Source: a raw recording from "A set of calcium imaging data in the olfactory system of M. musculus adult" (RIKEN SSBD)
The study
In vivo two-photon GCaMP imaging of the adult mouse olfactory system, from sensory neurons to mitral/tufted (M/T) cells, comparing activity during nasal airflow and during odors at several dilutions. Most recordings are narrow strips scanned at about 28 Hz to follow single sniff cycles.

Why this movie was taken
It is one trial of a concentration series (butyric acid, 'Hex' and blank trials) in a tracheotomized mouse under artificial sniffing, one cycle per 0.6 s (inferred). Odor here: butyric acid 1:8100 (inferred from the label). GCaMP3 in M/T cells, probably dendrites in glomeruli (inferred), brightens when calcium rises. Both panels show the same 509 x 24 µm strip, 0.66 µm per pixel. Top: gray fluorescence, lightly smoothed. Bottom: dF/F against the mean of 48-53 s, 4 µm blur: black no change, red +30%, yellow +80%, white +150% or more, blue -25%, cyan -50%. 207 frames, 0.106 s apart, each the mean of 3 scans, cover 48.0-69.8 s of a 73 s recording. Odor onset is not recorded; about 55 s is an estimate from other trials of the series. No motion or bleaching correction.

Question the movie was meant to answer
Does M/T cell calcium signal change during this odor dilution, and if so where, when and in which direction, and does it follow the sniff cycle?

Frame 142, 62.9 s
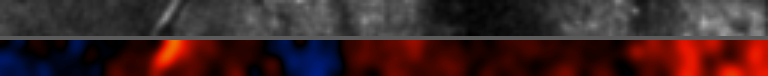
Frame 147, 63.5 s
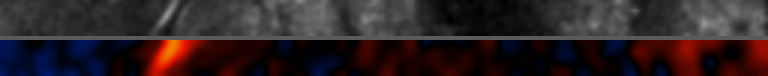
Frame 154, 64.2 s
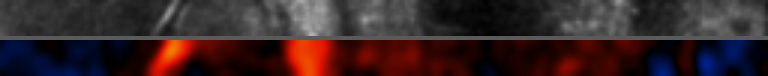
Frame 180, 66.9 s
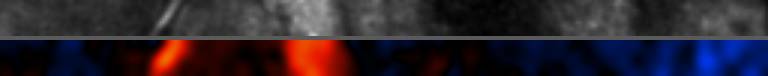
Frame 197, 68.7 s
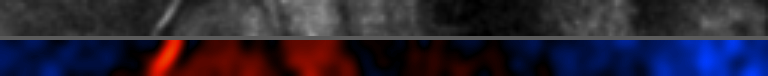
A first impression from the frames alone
Strongly driven patch goes silent after odor, then returns with large sniff-locked pulses. Frames and notes: the patch peaks near 135-145% at 55.4 s and sits about 10% below baseline without a beat from about 61.5 to 63.3 s. It then pulses to about 33-50% from 64.2 s and fades by 69.8 s. The rebound starts over 2 s after the inferred odor end, as the near-end response runs out, and far exceeds the resting beat. It follows the sniff, so nasal input still drives it; this is not simply a free-running after-burst. Per the notes it grows at 1:2700 and 1:900 and is absent in a blank. Inference: sensory neurons recover from adaptation or depolarization block while odor lingers. Release from inhibition or an off-response are alternatives.

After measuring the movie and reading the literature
Overdriven smell patch falls silent, then pulses again
In one mouse, in all three butyric acid trials opened, one patch of the olfactory bulb responded strongly, lost even its ordinary airflow rhythm for one to two seconds after the odor ended, then became active again in step with the artificial sniffs, more strongly and later at the highest dose.

What was not tested comes first: sensory axons, odor in the nose, repeats of a dose, an airflow stop and a separate structural channel. The return itself is measured; its cause is inferred.

In the 1:8100 trial the patch at 191-223 µm jumps to at least 131% and has lost nine tenths of that by 59.2 s, with odor still on. At the inferred odor end, about 61.4 s, it drops to -9.1% (baseline SD 0.9) and its airflow beat falls from 5.2 to 0.4 points while neighbours keep beating. The beat returns at about 63.4 s and the level reaches 45% near 66 s. The gray panel agrees, and only this patch passes a rebound test: 2 of 32 bins, against 0 of 32 in the blank.

The patch rebounds in 3 of 3 butyric trials, 0 of 1 blank and 0 of 1 Hex. Maxima rise with dose (45, 65, 84%). Onset is later only at 1:900 (63.9, 64.0, 64.8 s). The beat grows as well, to 1.7, 4.2 and 6.0 times rest. A left-end glomerulus loses its beat in 3 of 3 butyric trials and rebounds in 2 of 3, at the higher doses. These are single trials, and dose is confounded with trial order.

Much speaks against a simple overdrive rule. Of 12 strongly driven region-trials, 6 have no rebound, including both Hex cases and the right-end region at two doses; only 5 show silence then return. The oblique process rises without losing its beat at two doses. Hex gives the patch an equal or deeper undershoot (-11.7%) and only the ordinary beat afterwards. Something beyond strong drive is needed.

I still favour, at about 40%, an overdriven input that recovers while butyric acid lingers. The later decay of the right-end region at higher dose (64.1, 64.8, 69.8 s) fits that. A bulb off-response is close behind at 30%. The right-end region is not its trigger, since at 1:900 the patch was at 43% while that region was still at 31%. At the two lower doses the rebound has the resting airflow phase, so weak odor and raised airflow drive cannot be told apart.

Nearest opened paper: on-plus-off M/T glomeruli, 28/500. What remains new is the lost airflow beat before a dose-graded, sniff-locked return, for two glomeruli in one mouse. The source could not be read, nor could Lecoq 2009. The deciding test is sensory-axon imaging of the same glomerulus with measured odor.

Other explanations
1) Bulb off-response or release from inhibition, about 30%.
For: undershoot precedes the rise; on-plus-off M/T glomeruli are known and were not seen in sensory input (28/500); half of strongly driven region-trials do not rebound, so the effect is glomerulus-specific.
Against: Hex has an equal or deeper undershoot and no large rebound (1 of 1). The right-end region cannot be the releasing source: at 1:900 the patch was at 43% while that region was still at 31%. Unseen glomeruli could be the source.

2) Raised gain of airflow (mechanosensory) drive, about 15%.
For: phase near rest at 2 of 3 doses; beat 1.7, 4.2 and 6.0 times rest.
Against: at 1:900 phase is about 60-80 deg ahead of rest; a large tonic rise comes with it.

3) Second arrival of odor from tubing or exhaled air, about 12%.
For: odor flow unmeasured.
Against: at 1:8100 the left-end glomerulus, which had responded more strongly, stays near zero. It may still be adapted.

4) Motion, focus, bleaching or display, under 3%.
Against: registration, spatial confinement, dose dependence, blank. The gray panel is not a separate structural channel, so a focus control is strictly missing.

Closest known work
Nearest opened: PMC8474650 (Storace and Cohen 2021; passages read). Same: two-photon M/T glomeruli with both on and off responses, 28/500 measurements, not seen in sensory input. Left as new: loss of the airflow beat between the two, sniff-locked return, and growth with dose. The passages read mention none of these. It favours a bulb origin, against my reading.

PMC4585128 (passages read): 30-s odor habituates glomeruli at the periphery, since nerve stimulation still works. No rebound in the passages read.

PMC11908152 (passages read): sensitive M/T glomeruli respond less at high dose, explained by inhibition rather than rapid adaptation. No after-odor return in the passages read.

PMC4219419 (passages read): occasional mitral off-responses, none in tufted cells.

PMC3578271 (passages read): off-responses in juxtaglomerular neurons.

PMC7378796 (passages read): sniff-locking; no odor rebound in the passages read.

PMC7335155 (passages read): odor antagonism in sensory axons; not this effect.

Not available: PMC6666444 (Lecoq 2009, peripheral adaptation at high odor) and PMC2269541. Lecoq may be closer than anything I opened.

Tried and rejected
- Motion: shift at most 0.25 px. Rebound-window correlation is 0.97 at 1:8100, 0.94 at 1:2700 and 0.88 at 1:900; the lower values come with strong signal change, but focus cannot be separately tested.
- Averaging or projection: each frame is 3 scans (0.106 s) against a 0.6 s cycle, the same in baseline and blank, so it cannot create the silence. The 4 µm blur is small beside a 32 µm patch. There is no z-projection. Undersubtracted detector offset makes dF/F too small, not too large. The excerpt ends at 69.8 s, so the 1:900 fade is unseen, and the baseline is only 5 s.
- Splices: none.
- Airflow stopping: rejected, neighbours keep beating.
- Right-end region as the timer: fits 1:8100 and 1:2700, fails at 1:900.
- 'Any strongly driven patch rebounds': rejected, 6 of 12 show none.
- My earlier statement that the return is mostly tonic holds at 1:8100 only.
- Sniff locking as proof of odor drive: not accepted, since airflow alone gives a beat.
- The 15% rise and 80% drive cut-offs were chosen after seeing the traces.
- First color map was wrong; re-derived from pixels.

